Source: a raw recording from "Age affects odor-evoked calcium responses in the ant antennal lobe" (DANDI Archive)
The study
The authors image calcium in the antennal lobe of living clonal raider ants (Ooceraea biroi) to ask whether odour coding differs between young, nurse-like workers (about two weeks old) and older, forager-like workers (about two months old). Ants were given five general odorants, two alarm pheromones or paraffin oil solvent; odorants were at 3% or 48%.

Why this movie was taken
It is one of many recordings in that collection, not chosen for its content. A 61-day-old worker (clonal line B; ie1-DsRed, ObirOrco-QF2, 15xQUAS-GCaMP6s) gets 3% 4-methyl-3-heptanol, an alarm pheromone, triggered from 2.4 to 7.4 s. Two-photon GCaMP6s reports calcium in Orco-positive olfactory sensory axons in the glomeruli of the right antennal lobe; up is lateral, right is anterior. Top row: mean of 4 planes 25-70 µm deep; bottom: mean of 4 planes 85-130 µm deep. Left: fluorescence; right: dF/F against the first 3 volumes (dark grey none, brighter a rise, black a fall). 40 volumes, 1.21 s apart, 0 to 47.18 s; 0.385 µm per pixel. Only 8 of 33 planes are used, so some glomeruli are missed. Planes are aligned in x and y only: depth shifts can cause flicker or mottling, and bleaching can cause slow dimming.

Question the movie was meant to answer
Does calcium in the antennal lobe change around the odour stimulus in this older ant, and if so where, when and for how long?

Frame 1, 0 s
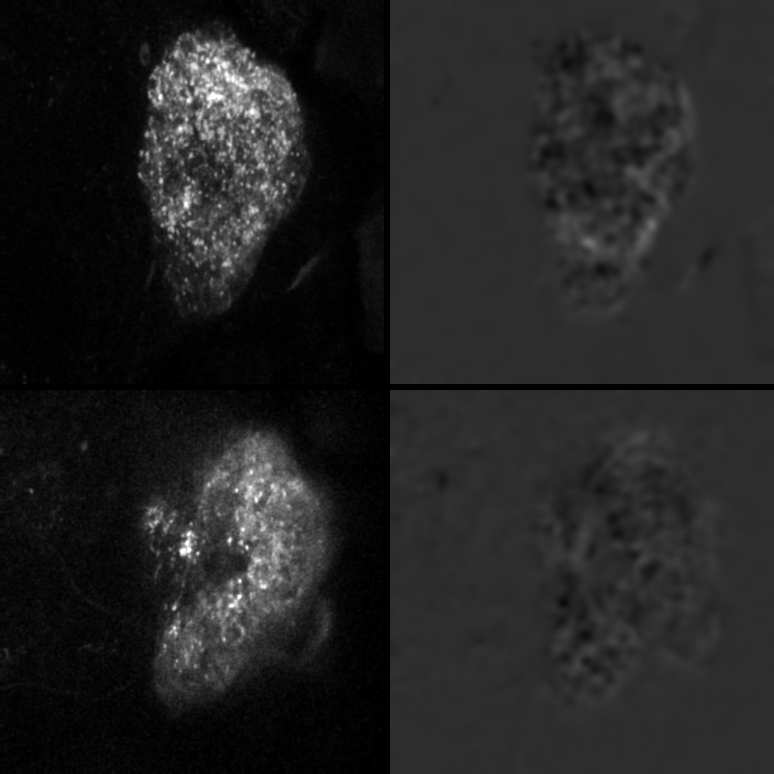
The olfactory sensory neurons of this ant's antenna send their axons into the right antennal lobe, where GCaMP6s in the Orco-positive axons reports calcium. In insects generally, neurons sharing an odorant receptor converge on the same glomerulus. Odour binding opens receptor–Orco channels, spikes travel down the axons, and calcium entering the terminals drives transmitter release onto projection neurons and local interneurons, which are unlabelled here. Clonal raider ants have about 500 glomeruli, and earlier imaging found that alarm pheromones excite only a few of them. The test is whether 3% 4-methyl-3-heptanol does so in this forager-aged worker.

The lobe is now at rest, 2.4 s before the stimulus. Labelled terminals pack the superficial neuropil in dense puncta, while deeper they curve around a dark core that probably holds unlabelled fibres or neurites, with a few bright clusters on its posterior side. This resting brightness reflects axon density and sensor level as well as calcium, so bright spots need not be active glomeruli. The dF/F maps show only fine mixed light and dark mottling, stronger superficially and partly along the anteromedial edge, which fits slight depth movement better than firing. No glomerulus-sized rise stands out, as expected in a volume that itself belongs to the baseline.

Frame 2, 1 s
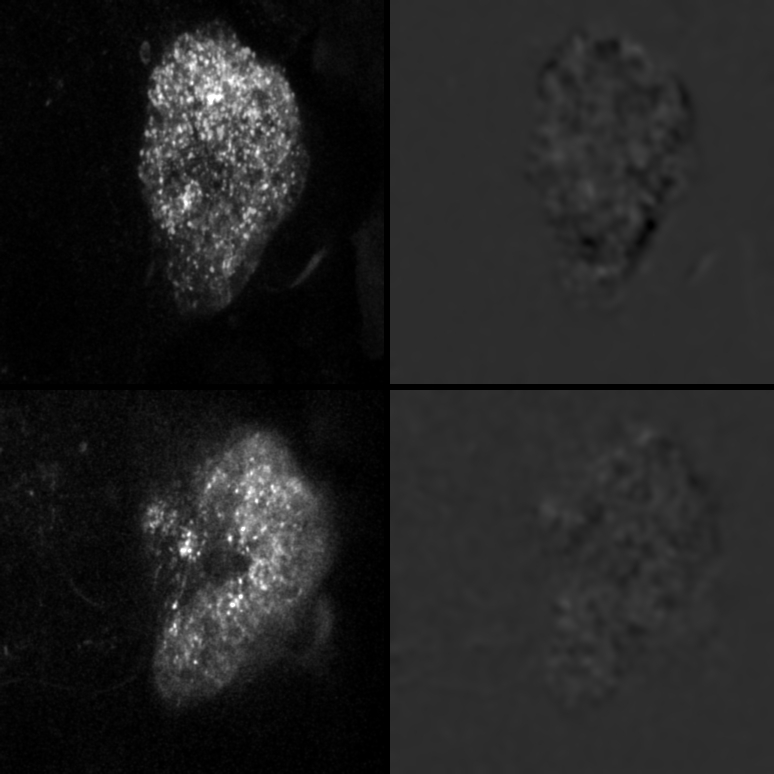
The sensory axons are still at rest, about 1.2 s before the odour is triggered, and no glomerulus has visibly switched on at either depth. The superficial terminals keep the same punctate pattern, and the deep clusters posterior to the dark core are unchanged, so their brightness so far looks like steady resting signal rather than bursts of firing.

The one clear difference supports the earlier reading of depth movement. The thin anteromedial margin of the superficial lobe, which was above baseline, is now below it, while mottling elsewhere has softened. A separate thin strand outside the lobe also changes sign, from dark to faintly light. Tissue shifting slightly through the imaging planes would affect both, whereas shared odour-receptor activity would probably fill a compact glomerulus. Some reversal is also built in, because the three baseline volumes must average to zero change. This margin will therefore need caution once the pheromone arrives.

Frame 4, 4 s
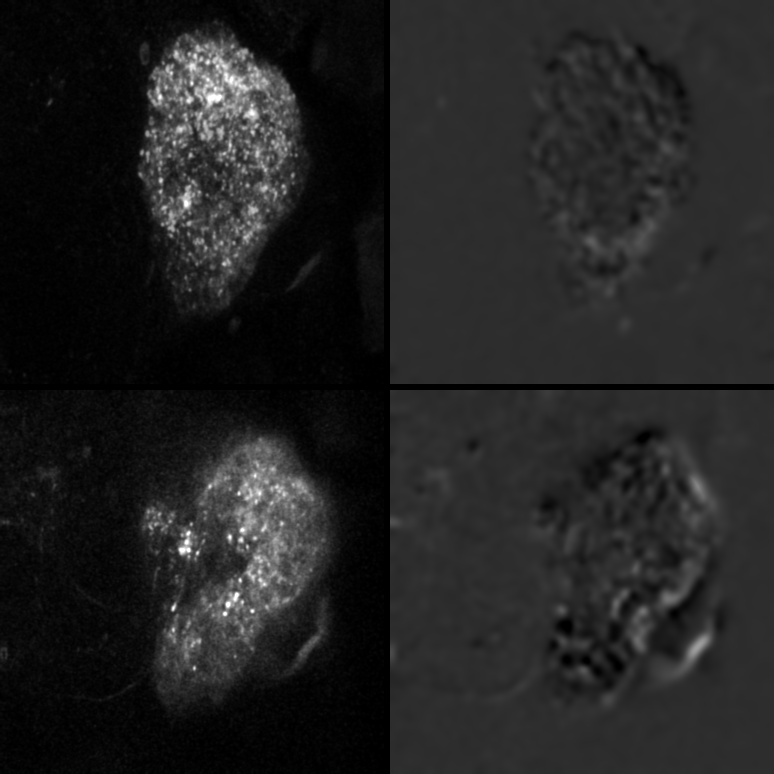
The brain has probably shifted in depth just as the alarm pheromone was triggered, and no olfactory glomerulus has yet responded clearly. The strand anteromedial to the lobe weakens in the superficial planes and sharpens strongly in the deep ones, as if the tissue had sunk relative to imaging. A small body medial to the lobe also comes into view. The deep neuropil gains a bright anterior to anteromedial rim while its medial lobe and lateral tip darken. That tip and a posterior cluster were already darkening at 2 s, but the large change comes by 4 s, about 1.2 s after the trigger.

A muscle contraction, perhaps an alarm reaction, or air delivery could have moved the brain; the movie cannot say which. The sensory terminals could already be filling with calcium, since GCaMP6s is fast enough. But the lighter patch anteromedial to the core lies amid paired bright and dark edges, so it is only a candidate and must persist to count as firing.

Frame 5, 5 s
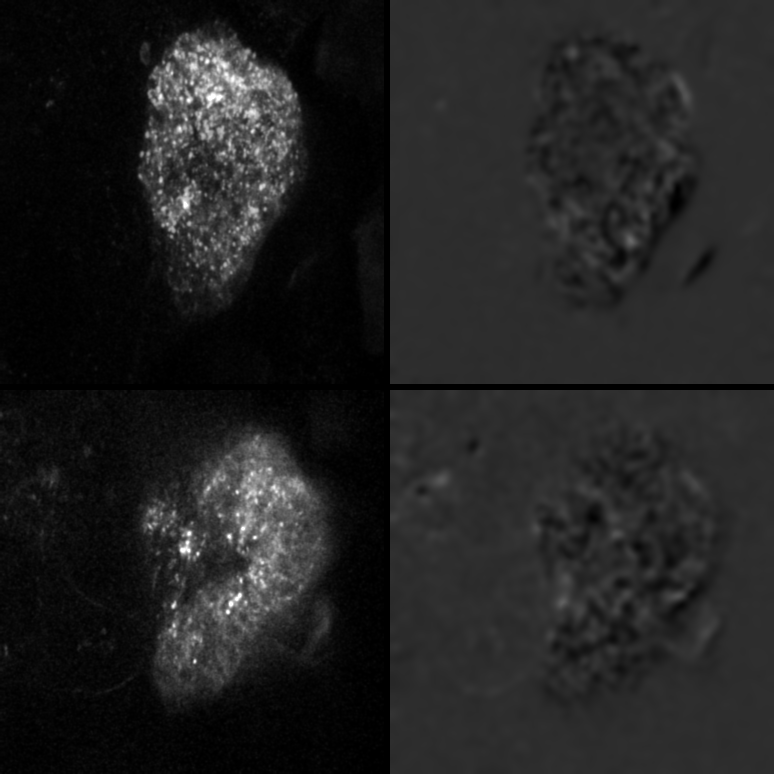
The brain is partly settling back from its jolt, and about 2.4 s after the trigger no glomerulus shows a convincing calcium rise. In the deep neuropil, the bright anterior rim weakens and the dark medial lobe and lateral tip soften toward baseline. The lighter patch anteromedial to the core has faded into mottling, failing the persistence test. Pheromone delivery is still on and GCaMP6s decays slowly, so sustained firing should have kept that patch bright; a very brief onset response is not ruled out.

The return is incomplete. The strand outside the lobe now fades at both depths, and the superficial anteromedial margin beside it turns dark while a thin arc on the anterolateral edge brightens. My earlier simple "sinking" is therefore too neat: the strand may now lie between the sampled depths, or the tissue may be tilting. A small superficial light spot near the medial end sits among dark flecks, so it too is unconvincing unless it lasts.

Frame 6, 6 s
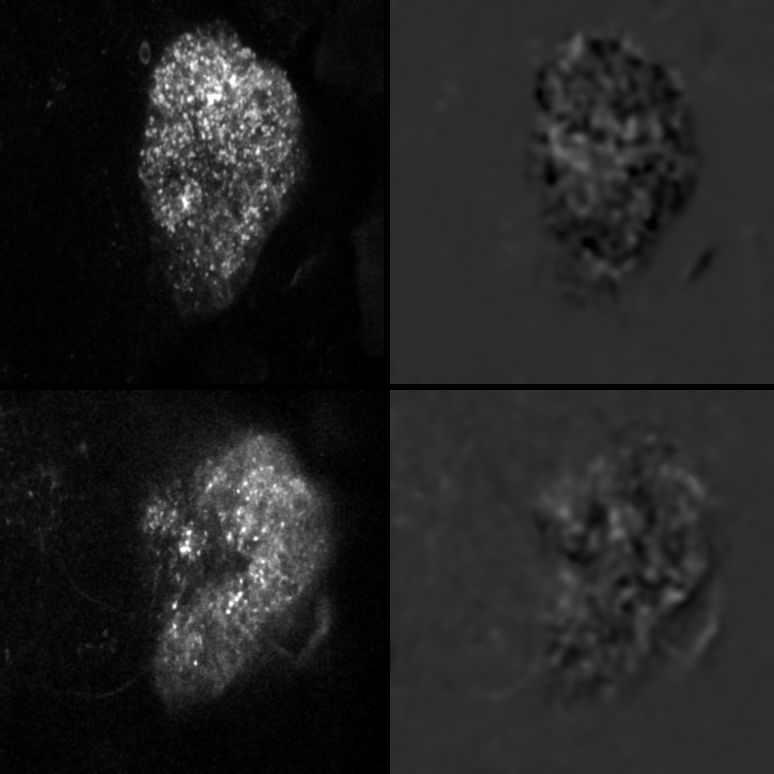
The brain appears to have shifted again about 3.6 s after the trigger, while the pheromone is still being delivered, so the settling seen at 5 s was not a lasting recovery. The superficial lobe now carries coarse light and dark mottling throughout, with dark flecks along its margins. Outside the lobe, the strand partly returns in the superficial planes and becomes a sharper bent outline in the deep ones, which calcium in sensory terminals would not explain.

Within that mottling, superficial axons midway along the posterior side form a lighter patch that was absent at 5 s. It is broad enough to be a glomerular response, but dark flecks border it and similar light patches lie anterior to it, so it remains only a candidate. Deep light patches lateral to the core and at the posterolateral edge are equally uncertain. The earlier superficial medial spot has weakened, arguing against sustained firing there. Persistence once the tissue steadies would favour calcium.

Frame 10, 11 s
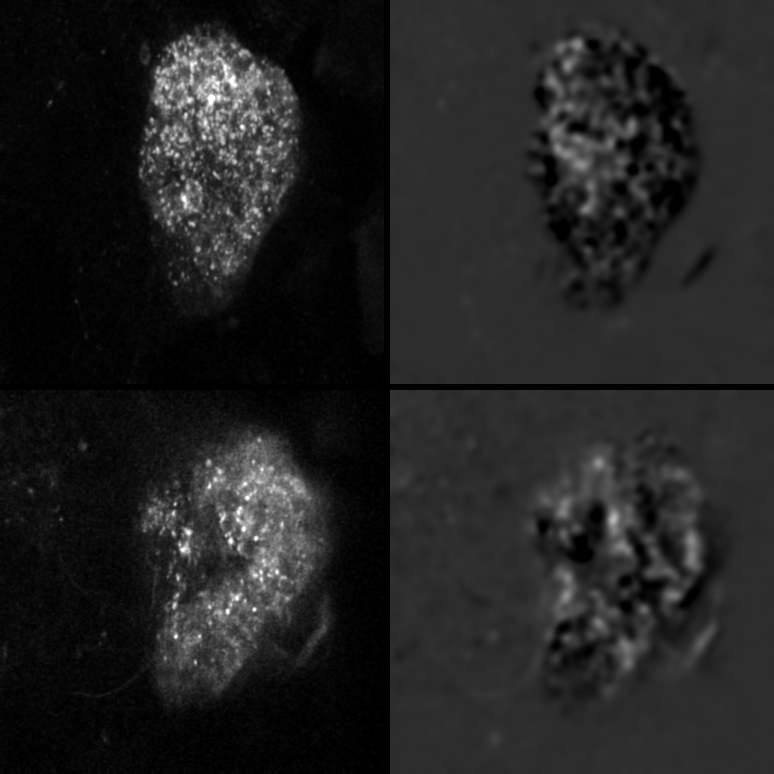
Sensory axons in two small parts of the deep lobe begin to brighten around pheromone offset, and these are the first good candidates for an odour response. One patch lies at the anterior edge of the deep neuropil, the other on the anterior side of the medial lobe. Both were flat at 6 s, reach about 15% above baseline at 7 s and about 30-36% by 11 s. The odour must travel from the valve to the antenna, so an onset nearly 5 s after the trigger can still be odour-driven. Calcium entering terminals that share a receptor would explain a compact rise that builds over several volumes.

The brain also swings in depth: the strand outside the lobe brightens in the deep planes at 7 and 10 s and reverses at 8 and 11 s. The superficial posterior patch comes and goes with these swings, strongest at 8 and 11 s, as do deep patches lateral to the core and on the posterolateral edge. Different axons entering the planes probably explain those. The two anterior patches keep climbing through both sides of the swing, which displacement alone does not predict.

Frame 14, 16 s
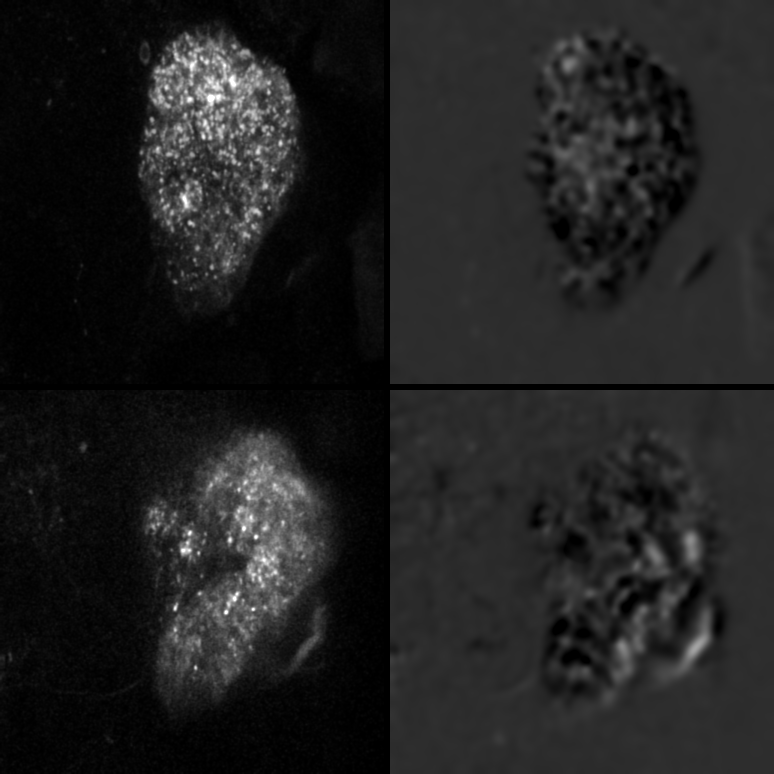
The deep sensory terminals at the anterior edge and on the medial lobe's anterior side stay bright 4-9 s after the pheromone ended, so the likely odour response is sustained. Both sites hold about 30-44% above baseline through four volumes, with the medial site strongest near 13 s. A smaller third patch anterior to the dark core, beside its bright terminals, is present too and is clearest at 16 s. Firing that continues after offset, or odour lingering at the antenna, could keep calcium high; the movie cannot separate these.

The brain is still moving. Deep patches lateral to the core and on the posterolateral edge strengthen by 15 s, then vanish within one volume at 16 s, together with the bright puncta there, as the strand outside the lobe sharpens. Such coordinated swapping fits different terminals entering the imaged depths. The two anterior sites survive that same shift, which separates them from the patches made by movement. The superficial posterior patch fades unevenly with its dark surroundings, and much of the medial lobe behind its bright border stays dark, so a depth offset remains.

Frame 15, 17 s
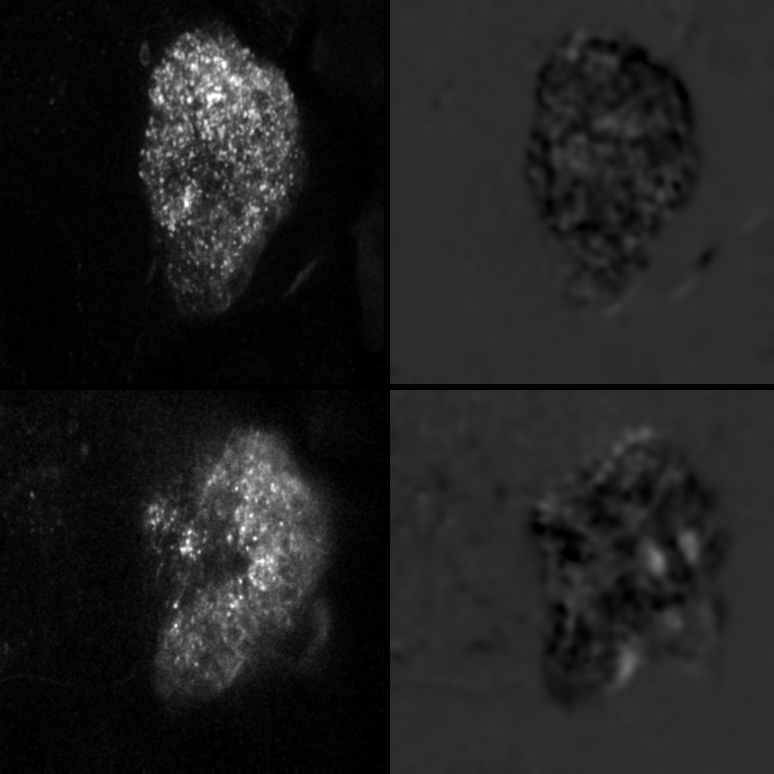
Three compact groups of deep sensory terminals stand out nearly 10 s after the pheromone ended, and this volume gives the clearest view of the odour response so far. They lie at the anterior edge, just anterior to the dark core, and on the anterior side of the medial lobe. Each is roughly 7-9 µm across, a plausible size for a small glomerulus, and 16-27% above baseline. The deep tissue has swung close to its starting position, so most mottling lateral to the core has faded; displaced terminals should have faded with it, but these three have not.

In another trial of this ant with the same pheromone, patches at the same three places brighten and persist, whereas after paraffin oil none does. Calcium in a few glomeruli tuned to 4-methyl-3-heptanol is therefore the likeliest reading. The brain has not fully returned: the posterior clusters are darker, a thin light line follows the posterolateral edge, and the strand outside the lobe blurs in the deep planes. The faint superficial patch near the lateral tip has largely gone, so it probably came from movement.

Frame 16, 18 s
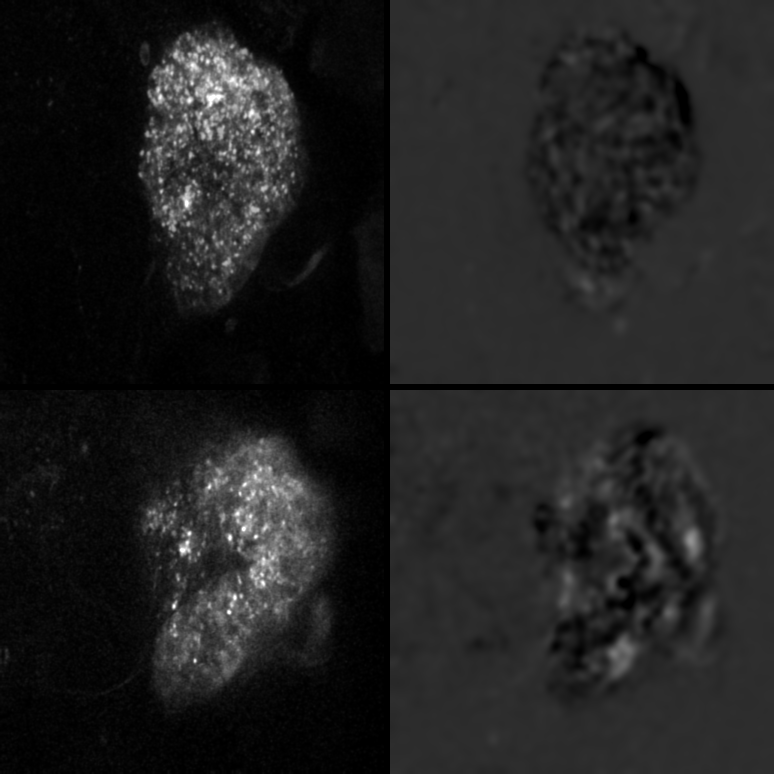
The ant's brain moves again nearly 11 s after the pheromone ended, but the terminals of all three responding deep sites stay above baseline. The anterior-edge site returns to about 42% and the medial lobe's anterior site to about 30%. The third, anterior to the core, loses its compact outline and becomes narrow curved bands at about 14%. Calcium decay would dim a patch without making paired bands, so the change of outline probably reflects movement laid over a response that is still there.

Other changes follow the tissue. The lateral tip flips to dark, the posterolateral line breaks up, and the small body medial to the superficial lobe reappears, as in the 4 s jolt. Superficial mottling softens except along the darker anterolateral margin, which suggests tilt rather than uniform sinking. Strong darkening beside the medial site shows that its exact size cannot be read from one volume. Its presence in every volume since 7 s, at several tissue positions, is the better evidence for calcium.

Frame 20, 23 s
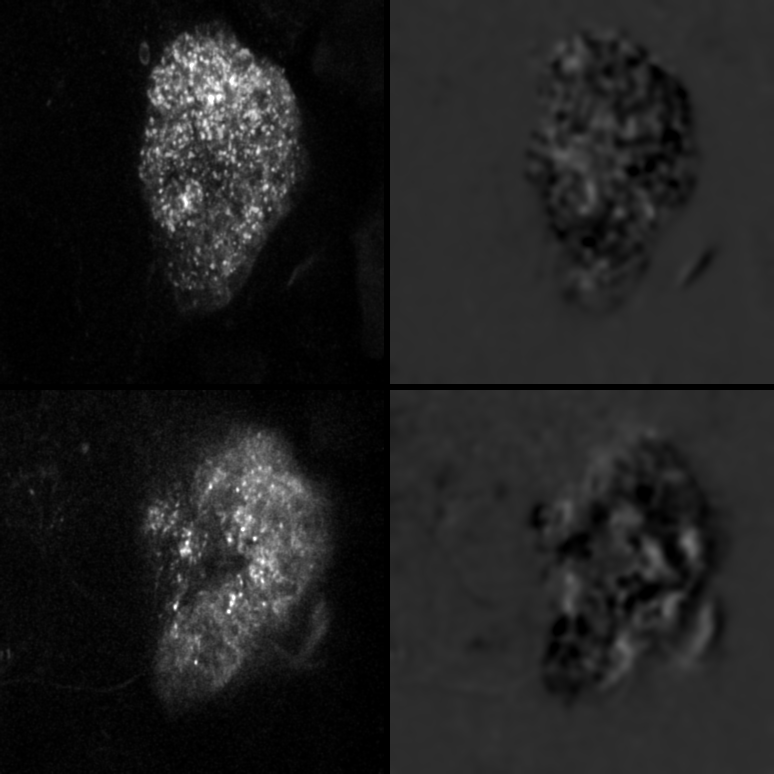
The three deep glomerular sites keep raised calcium 11-16 s after the pheromone ended while the ant's brain swings around them. The anterior-edge site eases from about 40% to 27%, the medial lobe's anterior site lies between 16 and 28%, and the site anterior to the core stays near 13-20%. At 21 s the deep tissue matches its starting position better than in most volumes since the jolt, yet all three remain visible. A position offset should nearly vanish there, so sustained calcium explains them better.

Movement still changes their outlines. The medial patch looks broad at 22 s and narrower at 21 and 23 s, and the one by the core alternates between a band and a patch. A fainter spot appears at 21-22 s on the anteromedial border, between the anterior edge and the medial lobe, but fades at 23 s, so it is only a possible fourth site. The superficial posterior patch returns abruptly at 22 s amid deepening dark flecks and weakens by 23 s, as expected if tissue revisits a position rather than if axons respond late.

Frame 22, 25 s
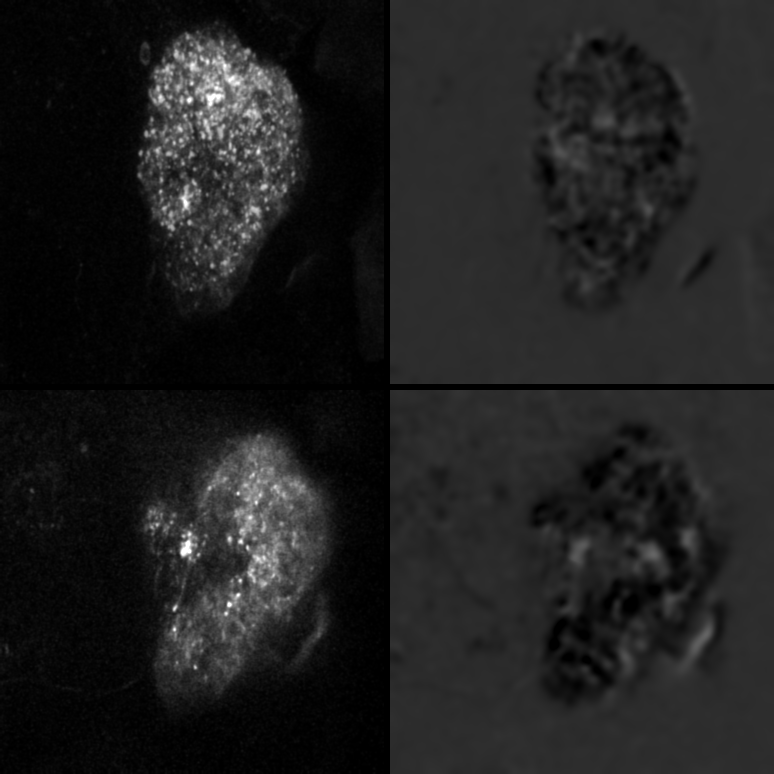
The ant's brain makes another swing through depth about 18 s after the pheromone ended, and the responding terminals dim at two sites but not at the third. At 24 s the anterior-edge, core and medial sites are all clearly raised. At 25 s the anterior-edge patch falls to about 13% and the medial one to about 8%, while the core patch becomes compact and stays near 20%. Calcium may be clearing slowly, but unequal changes within one volume, as the whole deep lobe darkens, also require tissue movement.

The swing is plain elsewhere. At 24 s the strand outside the lobe recovers in the superficial planes and the small medial body reappears; by 25 s both reverse. Deep terminals lateral to the core lose many bright puncta, much as at 16 s. One posterior terminal cluster beside the core flips from below to above baseline. A cluster in the same place also brightens late in a paraffin oil trial of this ant, so its rise need not be a response to the pheromone. Superficial mottling softens at 25 s, and the lower posterior patch has largely faded.

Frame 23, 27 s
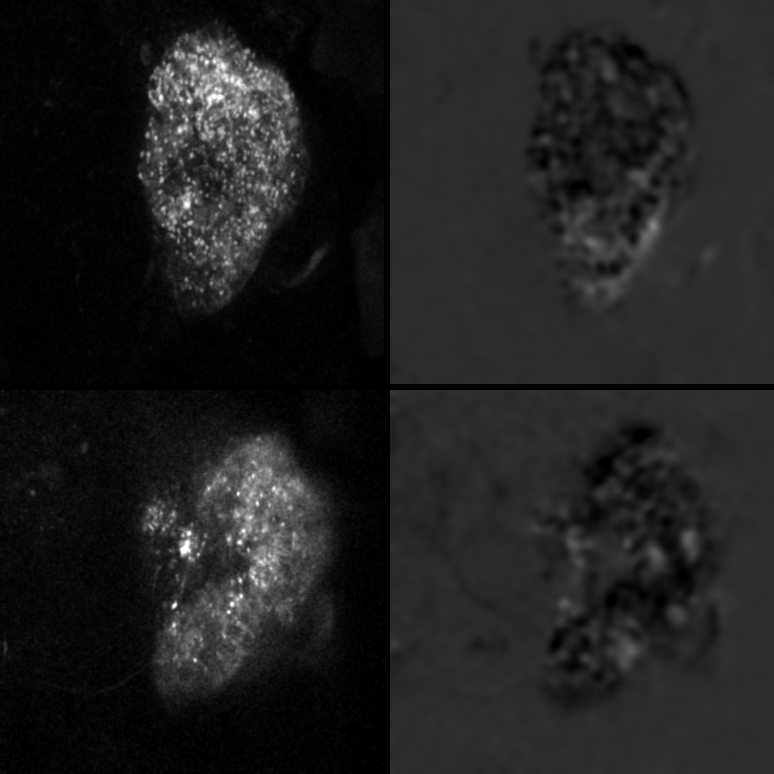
The three deep sites still carry raised signal about 19 s after the pheromone ended, near 15-19% above baseline, while their surroundings are dark. The anterior-edge and medial patches strengthen again as the brain swings back in a single volume, so part of their volume-to-volume change is positional. Their survival on both sides of the swing still favours calcium beneath the movement. A separate faint spot medial to the anterior-edge site returns where it lay at 21-22 s; its coming and going leaves it uncertain.

The strand outside the lobe returns superficially, from well below baseline to above it, while it blurs in the deep planes. The superficial anteromedial margin brightens with it as a thin crescent reaching the medial tip, lined inside by dark flecks. A crescent that follows the lobe's boundary suggests more of the edge entering the imaged depth; odour-driven calcium should fill particular glomeruli. The lower superficial posterior patch brightens with this margin, and the posterior cluster beside the core weakens, so neither adds to the response.

